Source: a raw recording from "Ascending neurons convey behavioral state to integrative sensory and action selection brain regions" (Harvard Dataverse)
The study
A screen of Drosophila ascending neurons, which project from the ventral nerve cord to the brain. Axons were imaged in the neck connective by two-photon microscopy while tethered adult females behaved on a spherical treadmill, to ask what each line's neurons encode.

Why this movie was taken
It is one of 50 such videos, one per line; lines label different neurons and are not mutual controls. SS36112 split-Gal4 drives OpGCaMP6f (cyan, calcium) and tdTomato (red, activity-independent); overlap looks whitish. Top: side camera, fly facing right, scale unknown. Bottom: simultaneous axon cross-section, about 0.16 µm/pixel horizontally, vertical scale unknown. White outlines and magenta numbers are burned-in ROI marks and can hide axon signal. The excerpt runs 0 to 9.97 s at 30 frames/s; the two-photon image updates only about 4.3 times/s. A CO2 puff from a needle in front of the fly lasts from 4.4 to 6.5 s (±0.2 s). The window was picked automatically from the authors' fluorescence traces. The rendering is noisy, compressed and shrunk, not dF/F; speckle can mask small changes, and black margins are probably padding or motion correction.

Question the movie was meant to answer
Does fluorescence in the marked axons change during the excerpt, and does any change relate in time to the fly's behaviour or the puff?

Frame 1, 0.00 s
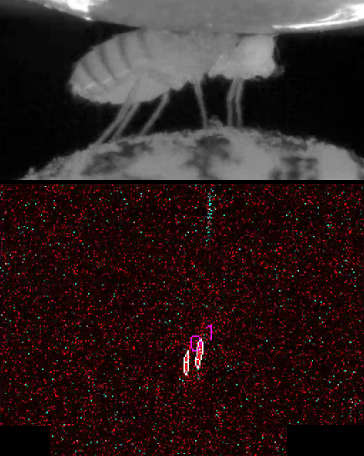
Ascending neurons have cell bodies and dendrites in the ventral nerve cord, the fly's counterpart of a spinal cord, and send axons through the neck to the brain. They can report what the legs and body are doing, or are about to do, so the brain can interpret sensory input and choose further actions. Here the SS36112 axons are cut in cross-section in the neck connective, where two profiles lie close together, probably a left-right pair. Spikes arriving in these axons should open voltage-gated calcium channels, and calcium binding brightens OpGCaMP6f, while tdTomato marks the axon regardless of activity. The later CO2 puff, which flies can sense and often avoid, will test whether these axons respond to the stimulus, to the behaviour it evokes, or to spontaneous behaviour.

For now the axons appear to be at low calcium: tdTomato fills both outlined profiles, with little OpGCaMP6f signal above the speckle. A streak far from the profiles shows mainly OpGCaMP6f-channel signal with only a little in the tdTomato channel, so it is probably other tissue, perhaps autofluorescent, rather than a labelled axon. The fly has its visible legs extended to the ball, and one frame cannot tell standing from the stance part of walking.

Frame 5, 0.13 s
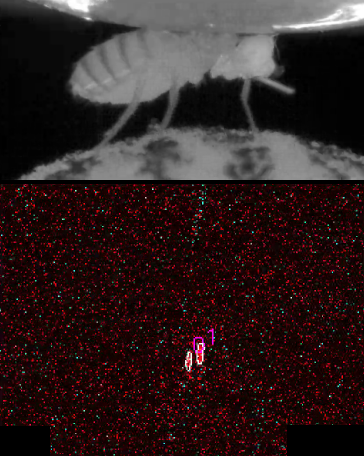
The fly is walking forward. One foreleg swings ahead of the head and is planted by 0.10 s, then the other is reaching forward by 0.13 s. Legs in stance sweep back with the ball, whose surface pattern rolls steadily toward the tail as they push. Alternating swings this quick fit fast walking, probably driven by leg motor circuits in the ventral nerve cord and adjusted by feedback from leg proprioceptors.

The SS36112 axons show no clear calcium rise during these steps: both profiles still carry tdTomato, with little OpGCaMP6f above the speckle. Their slight change in shape and position probably reflects movement of the neck tissue during walking, not activity. Forward walking alone therefore does not seem to drive these axons strongly, but only one new axon image falls in this interval, OpGCaMP6f is slower than a single step, and there is no resting period yet for comparison.

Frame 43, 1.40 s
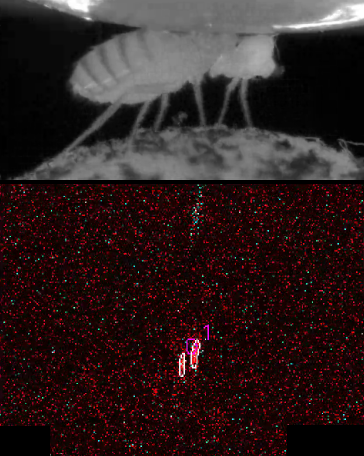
The fly keeps walking forward: its forelegs repeatedly reach ahead of the head and return to the ball, and surface features on the ball travel tailward beneath it through 1.40 s. By then the visible legs are all lowered, but the ball has kept moving over the last 0.2 s, so this is probably a moment between swings rather than a stop.

The SS36112 axons remain at low calcium throughout. tdTomato still fills both profiles, but OpGCaMP6f does not build up above the speckle across about five or six new axon images. This strengthens the earlier reading, because sustained firing over more than a second of stepping should have accumulated calcium slowly enough for the indicator to follow. These neurons probably do not report steady walking strongly, though weak or constant firing could be hidden. The profiles shift and tilt while tdTomato persists, consistent with neck tissue moving during locomotion.

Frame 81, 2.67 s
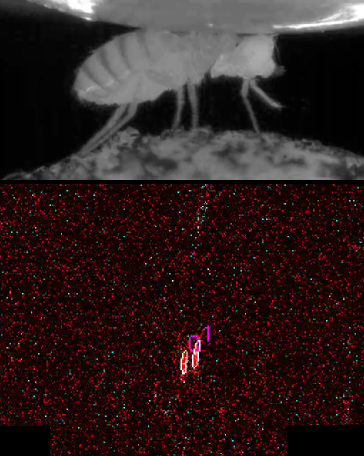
The fly walks forward briskly until about 2.2 s and then almost stops travelling for about half a second, while the SS36112 axons stay quiet. A foreleg is in swing at 1.60 and 2.03 s as a fibre stuck to the ball is carried tailward beneath the body. From about 2.2 to 2.67 s the ball is nearly still, yet the legs are not: a foreleg lifts and returns several times, a hindleg lifts at 2.40 s, a middle leg at 2.47 s, and a foreleg is raised again at 2.67 s. Propulsive walking drive has probably lapsed while single legs reposition. Front and middle legs being off the ball together at 1.60 s would suit the tripod-like coordination known from fast-walking flies, though this side view does not securely tell left legs from right.

In both axons tdTomato persists and OpGCaMP6f stays within the speckle, equally low during brisk stepping and in the images from the near-stop. Neither walking nor stopping therefore changes axonal calcium detectably. A large calcium load from steady walking-related firing should have begun to fade in the pause, so these neurons probably carry little signal for forward walking, although half a second is a short comparison.

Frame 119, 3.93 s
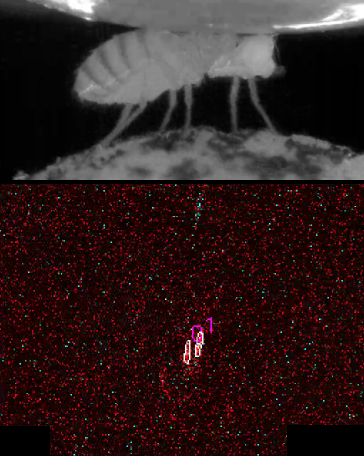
The fly moves forward in bursts with slow spells between them, while the SS36112 axons stay at low calcium. The ball creeps tailward until about 3.1 s and halts between about 3.13 and 3.30 s as the raised foreleg comes down. A burst of brisk walking follows from 3.30 to 3.60 s, with a middle leg far forward and a foreleg raised ahead of the head at 3.50 s. The ball then slows again, and all visible legs are lowered at 3.93 s. Legs keep lifting and landing during the slow spells, so the leg circuits are probably still active while propulsive drive fluctuates.

Neither axon shows OpGCaMP6f accumulating above the speckle around the halt, the burst or the slow spells, and tdTomato still marks both profiles. Changes in forward pace therefore evoke no detectable response here, although the full halt spans only about one axon image. The CO2 puff has not begun, making this intermittent walking the pre-stimulus baseline.

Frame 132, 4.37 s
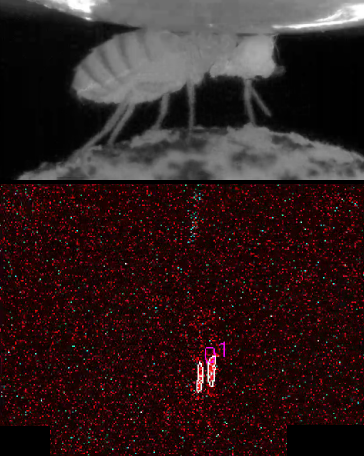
The fly keeps walking forward up to the expected start of the CO2 puff, and the SS36112 axons remain at low calcium. A foreleg reaches ahead at 4.00, 4.13 and 4.30 s, with forelegs lowered onto the ball in between. At 4.37 s one foreleg still hangs clear of the ball. The ball rolls tailward slowly at first and briskly again from about 4.1 s. This repeated swing and stance probably reflects an ongoing rhythm from leg motor circuits in the ventral nerve cord, with no halt or reversal yet.

Both axons keep their tdTomato, and OpGCaMP6f does not rise clearly above the speckle in the two new axon images. The axons shift together by about 2 µm sideways, and also along the other image axis, whose scale is unknown, probably because the neck tissue moves. Puff timing is uncertain by 0.2 s, so CO2 may have just begun or be about to. The absence of a response here therefore cannot test CO2 sensitivity, since neither sensory relay nor indicator may have had time to respond.

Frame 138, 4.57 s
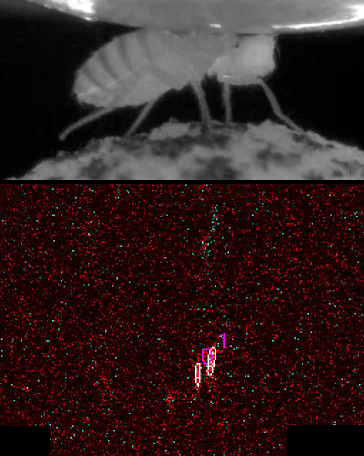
The fly stops walking forward and begins to back up, close to the expected start of the CO2 puff. The ball still rolls tailward until about 4.43 s, then reverses within a single frame and rolls headward from 4.47 s at about the speed of the preceding forward walking, slowing by 4.57 s. One foreleg stays planted far ahead while the other lifts and comes down further back, and a hindleg extends behind the abdomen, which fits stepping in reverse. In other flies, moonwalker descending neurons cause backward walking when stimulated and are active around brief natural retreats (PMC6197219); a similar command probably acts here. The timing suggests avoidance of the puff, but its onset uncertainty leaves chance open, and airflow could contribute as well as CO2.

The SS36112 axons show no clear OpGCaMP6f rise in the one new image, at 4.57 s, about 0.1 s after the reversal. That is too soon for a strong test, because firing would need time to build calcium and brighten the indicator.

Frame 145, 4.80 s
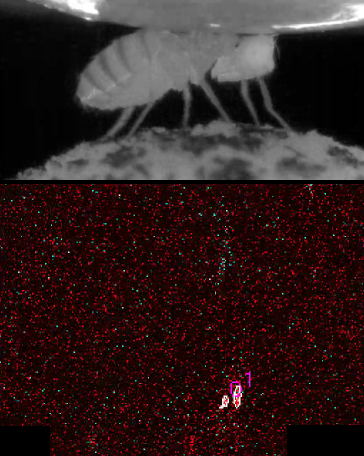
The fly keeps backing up, in surges rather than smoothly, now probably within the CO2 puff. Ball features beneath it jump headward by 4.60 s, nearly stall around 4.63 to 4.67 s, advance again by 4.73 s, then slip tailward through 4.80 s, undoing much of the second surge. A foreleg is lifted at 4.60 s and back on the ball by 4.63 s, while grounded legs are carried headward with the surface. Each surge probably comes from stance legs pushing the body rearward under a backward command. The slip could be a rebound between pushes or a moment when forward and backward drive compete.

The single new axon image, at 4.80 s, shows tdTomato with perhaps slightly more OpGCaMP6f inside the profiles. They are now so compact, and so covered by their outlines, that this is at most a hint. They have also shifted about 6 µm sideways from their usual position, probably because the neck tissue moves and deforms as posture changes. About 0.3 s into reversal, the axons may be starting to respond, but this image alone cannot show it.

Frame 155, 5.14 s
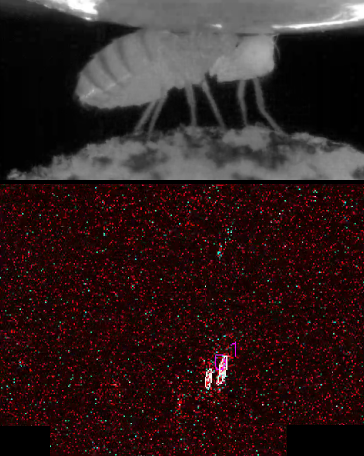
The SS36112 axons now become active: in the one new image, at 5.03 s, OpGCaMP6f brightens inside both profiles, most obviously along the lower part of the larger one. Bright OpGCaMP6f covers about 70% of the axon interiors, against roughly a third during forward walking, while tdTomato persists. Calcium has therefore probably risen in both axons, as expected if spikes have begun to arrive from the ventral nerve cord. The rise comes about half a second after both reversal and expected puff onset, so it could report the retreat, the stimulus or a posture linked to them. The profiles have moved and lengthened with the neck tissue, but that alone should not raise calcium signal relative to tdTomato.

The fly is still backing up, so the slip at 4.80 s was not the end of the retreat. One foreleg lifts at 4.87 to 4.90 s and is planted closer to the body by 4.97 s, and the middle legs step tailward by 5.04 s. The grounded hindlegs are carried headward as the ball advances in separate small jumps, slower overall than in the first surge. This ordered stepping suggests a reverse walking pattern in the leg circuits, rather than a brief startle.

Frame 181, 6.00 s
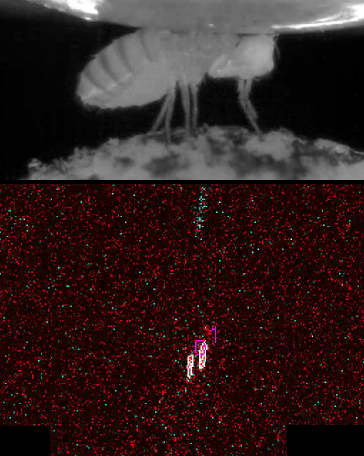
The SS36112 axons stay strongly active through this part of the puff. In all four new images, from 5.27 to 5.97 s, bright OpGCaMP6f fills about three quarters of the interiors of both profiles, turning what had been nearly pure tdTomato into overlap of the two markers. The two axons rise together, which fits a pair sharing input. They are back near their usual position by 5.27 s and stay bright, so the rise is not explained by tissue displacement. This is sustained calcium, probably from continued spiking.

The fly, meanwhile, barely moves over the ball. The ball edges headward between about 5.33 and 5.44 s and by small steps from about 5.87 s, with little movement in between. A middle leg lifts at 5.44 s and is set down further back, and the forelegs are drawn together and repeatedly cross or shift against each other, which could be small repositioning steps or brief rubbing. Backward drive has probably weakened. Axonal calcium is thus higher during creeping and near-standing than in the fastest retreat, so it does not simply follow backward speed. A held retreat state, leg posture or foreleg contact, or the puff itself, remain possible causes.

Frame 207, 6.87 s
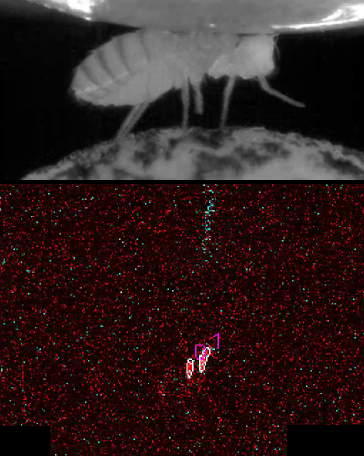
The axonal response fades before the fly walks forward again. OpGCaMP6f drops sharply in both profiles by 6.20 s, stays somewhat raised at 6.43 s, and is back within its earlier range by 6.67 s, while tdTomato fills the profiles again almost alone. Firing has therefore probably fallen by about 6.2 s. The puff was still expected to be on then, and the fly had just stopped creeping backward. That timing fits the end of the retreat somewhat better than the end of the stimulus, although an adapting response to CO2 or airflow would look the same.

The fly first stands almost still, drifting only slightly, while its forelegs stay close together, one crossing or lifted against the other until about 6.47 s. A foreleg then reaches ahead of the head by 6.54 s, the ball starts rolling tailward by about 6.67 s, and by 6.74 s the grounded hindlegs extend well behind the body. A middle leg is raised, and a foreleg reaches ahead again at 6.87 s. Forward drive has probably taken over in the leg circuits, perhaps because CO2 is falling, though the 0.2 s uncertainty leaves the cause open. The restart itself brings no new calcium rise so far.

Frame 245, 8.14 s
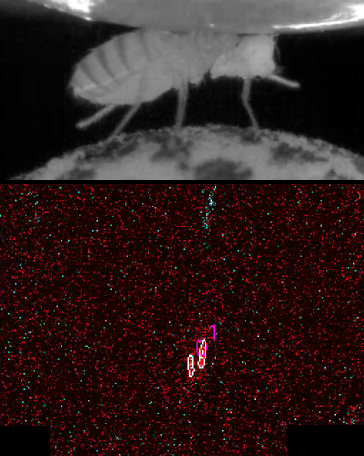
The fly settles back into sustained forward walking after the puff, although the restart was hesitant: the ball barely moves between 6.87 and 7.07 s while the raised foreleg is planted. By 7.30 s its pattern has shifted tailward and the hindlegs trail far behind. A middle leg and a foreleg are then both raised at 7.50 s, and by 8.14 s a foreleg reaches ahead while a hindleg is off the ball behind the abdomen. Front and hind legs lifting together would suit a tripod-like gait. Forward drive has probably regained control of the leg circuits as CO2 clears.

The SS36112 axons are quiet again: across about six new images OpGCaMP6f stays within its pre-puff range, with no lasting rise, and tdTomato persists as the profiles narrow and shift, probably with neck movement. The calcium rise was thus confined to the retreat and puff, with no separate response at puff offset or during renewed walking. Even the short standstill near 7 s stays dim, so standing still alone does not explain the earlier activity.

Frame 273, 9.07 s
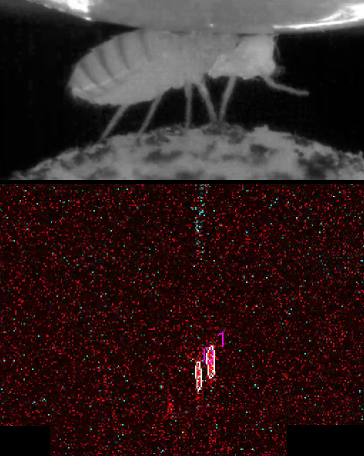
The fly keeps walking forward with a regular rhythm, more than two seconds after the expected end of the puff, so the retreat has left no visible lasting change in its walking. The forelegs reach ahead of the head at 8.14, 8.60 and 9.07 s, with both lowered at 8.77 s. A middle leg hangs just clear of the ball at 8.60 s, and a raised fibre ahead of the fly is carried tailward between 8.90 and 9.07 s. The leg circuits have probably returned fully to their forward pattern, at a pace much like the brisk walking before the puff.

The SS36112 axons stay at low calcium across about four new images. Their profiles shorten around 8.30 to 8.44 s, then lengthen and shift together while tdTomato persists, consistent with neck tissue moving rather than firing. Forward walking has now been sampled on both sides of the puff, and both periods are similarly dim, in contrast to the bright axons of the retreat and puff. Weak or constant firing during walking still cannot be excluded.

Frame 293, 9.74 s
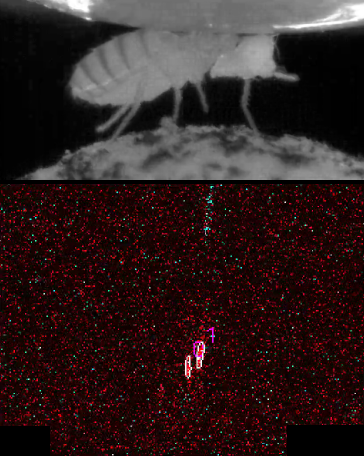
The fly keeps walking forward, more than three seconds after the expected end of the puff. A foreleg is planted by 9.17 s, a foreleg is raised at 9.30 to 9.40 s and down by 9.50 s, and one is raised again by 9.64 s, while the ball rolls tailward almost throughout. At 9.74 s a foreleg, a middle leg and a hindleg are off the ball together, which fits a tripod-like swing group, though the body sides remain uncertain. Leg circuits are probably keeping their coupled forward rhythm without a renewed reverse command.

The SS36112 axons stay at low calcium across three new images, with no lasting rise; tdTomato persists as both profiles shift and shorten, probably with neck movement. Without a retreat or a puff, the axons have not brightened again in the way they did around 5 to 6 s. This argues against strong coding of ordinary forward stepping, but a single episode cannot say whether the retreat, its posture or the stimulus matters.

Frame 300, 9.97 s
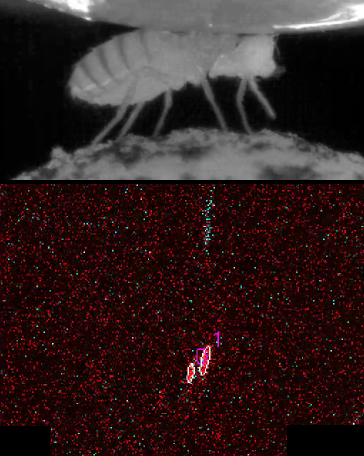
The fly is still walking forward briskly as the excerpt ends, with the ball rolling tailward. One foreleg reaches ahead at 9.74 s and is down by 9.80 s. The other is extended at 9.87 s, and by 9.94 s a foreleg and middle leg are raised again, almost repeating the 9.74 s pose. If these are the same legs, a full step takes about 0.2 s, close to the interval between axon images. Step-by-step firing therefore could not be resolved here, only its slow build-up.

The one new axon image, at 9.94 s, shows both profiles shifted and reshaped, probably by neck movement, with tdTomato but no clear OpGCaMP6f rise. The distant streak lengthens and gains some tdTomato-channel signal, which probably reflects tissue movement or autofluorescence. The excerpt thus ends with the axons quiet during forward walking. Their one clear calcium rise, from about 5.0 to 6.0 s, fell within the retreat and the puff, so SS36112 neurons probably signal something about backing away, its posture or the stimulus, rather than forward stepping.

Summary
Ascending neurons carry information from the ventral nerve cord to the brain. When they fire, calcium enters their axons and OpGCaMP6f should brighten, while tdTomato marks the axons regardless of activity. From 0 to about 4.4 s the fly walks forward, probably under rhythmic leg-circuit control, with a near-stop at about 2.2 to 2.67 s, a halt at 3.13 to 3.30 s and slow spells between. Close to the expected puff onset, the ball reverses abruptly at about 4.45 s and rolls headward as the fly backs up. The retreat comes in surges, weakens to small creeping steps by 5.2 to 6.0 s while the forelegs shift against each other, and gives way to a near-pause. Forward walking resumes by about 6.67 s, close to the expected puff end, hesitates until about 7.07 s, then continues to 9.97 s. This sequence suggests CO2 avoidance, with backward drive temporarily replacing forward drive. Both SS36112 axon profiles, probably a left-right pair, are dim during forward walking, brighten together by 5.03 s, stay bright to 5.97 s, fade from 6.20 s and are back to baseline by 6.67 s. tdTomato persists throughout.

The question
Yes: fluorescence in both marked axons changes once, and the change falls within the retreat and the puff. Bright OpGCaMP6f covers about a third of the axon interiors during forward walking and 70 to 78% from 5.03 to 5.97 s. The rise becomes clear about half a second after reversal and expected puff onset (a hint at 4.80 s is uncertain). It falls by 6.20 s, before the expected puff end and before forward walking returns, just after creeping backward stops. It does not follow backward speed, which was greatest before the rise, and it is absent in brisk walking and in the pauses near 2.4 and 7.0 s. The movie cannot separate retreat, leg posture or foreleg contact, CO2 and airflow, because they overlap in one trial. Speckle and outlines hide weak signals, and axon images come too slowly to resolve single steps.

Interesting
1. The axonal response outlasts the fast retreat and fades while the puff should still be on. These neurons may report a state or posture of backing away, or an adapting stimulus response. Confidence that the rise is real is high, and on its cause low. Test: compare puffs that do and do not evoke retreat, air with CO2, and spontaneous or optogenetically driven backward walking.

2. The axons shift about 6 µm sideways at 4.80 s if the stated scale applies, and are back near their usual position by 5.27 s. A smaller shift appears at 4.33 s, before the ball reverses. Neck or body posture may change around the reversal and strain the connective. The calcium rise persists after the axons return, so displacement does not explain it. Test: track tdTomato against head and abdomen posture over many retreats.

3. The distant OpGCaMP6f-channel streak, which also carries some tdTomato-channel signal, shifts in the same general direction as the axons at 4.80 s, so it is probably tissue, perhaps autofluorescent cuticle or trachea. A weakly labelled process is less likely. Confidence is moderate that it is tissue and low on identity. Test: image flies without the driver and examine emission spectra and anatomy.

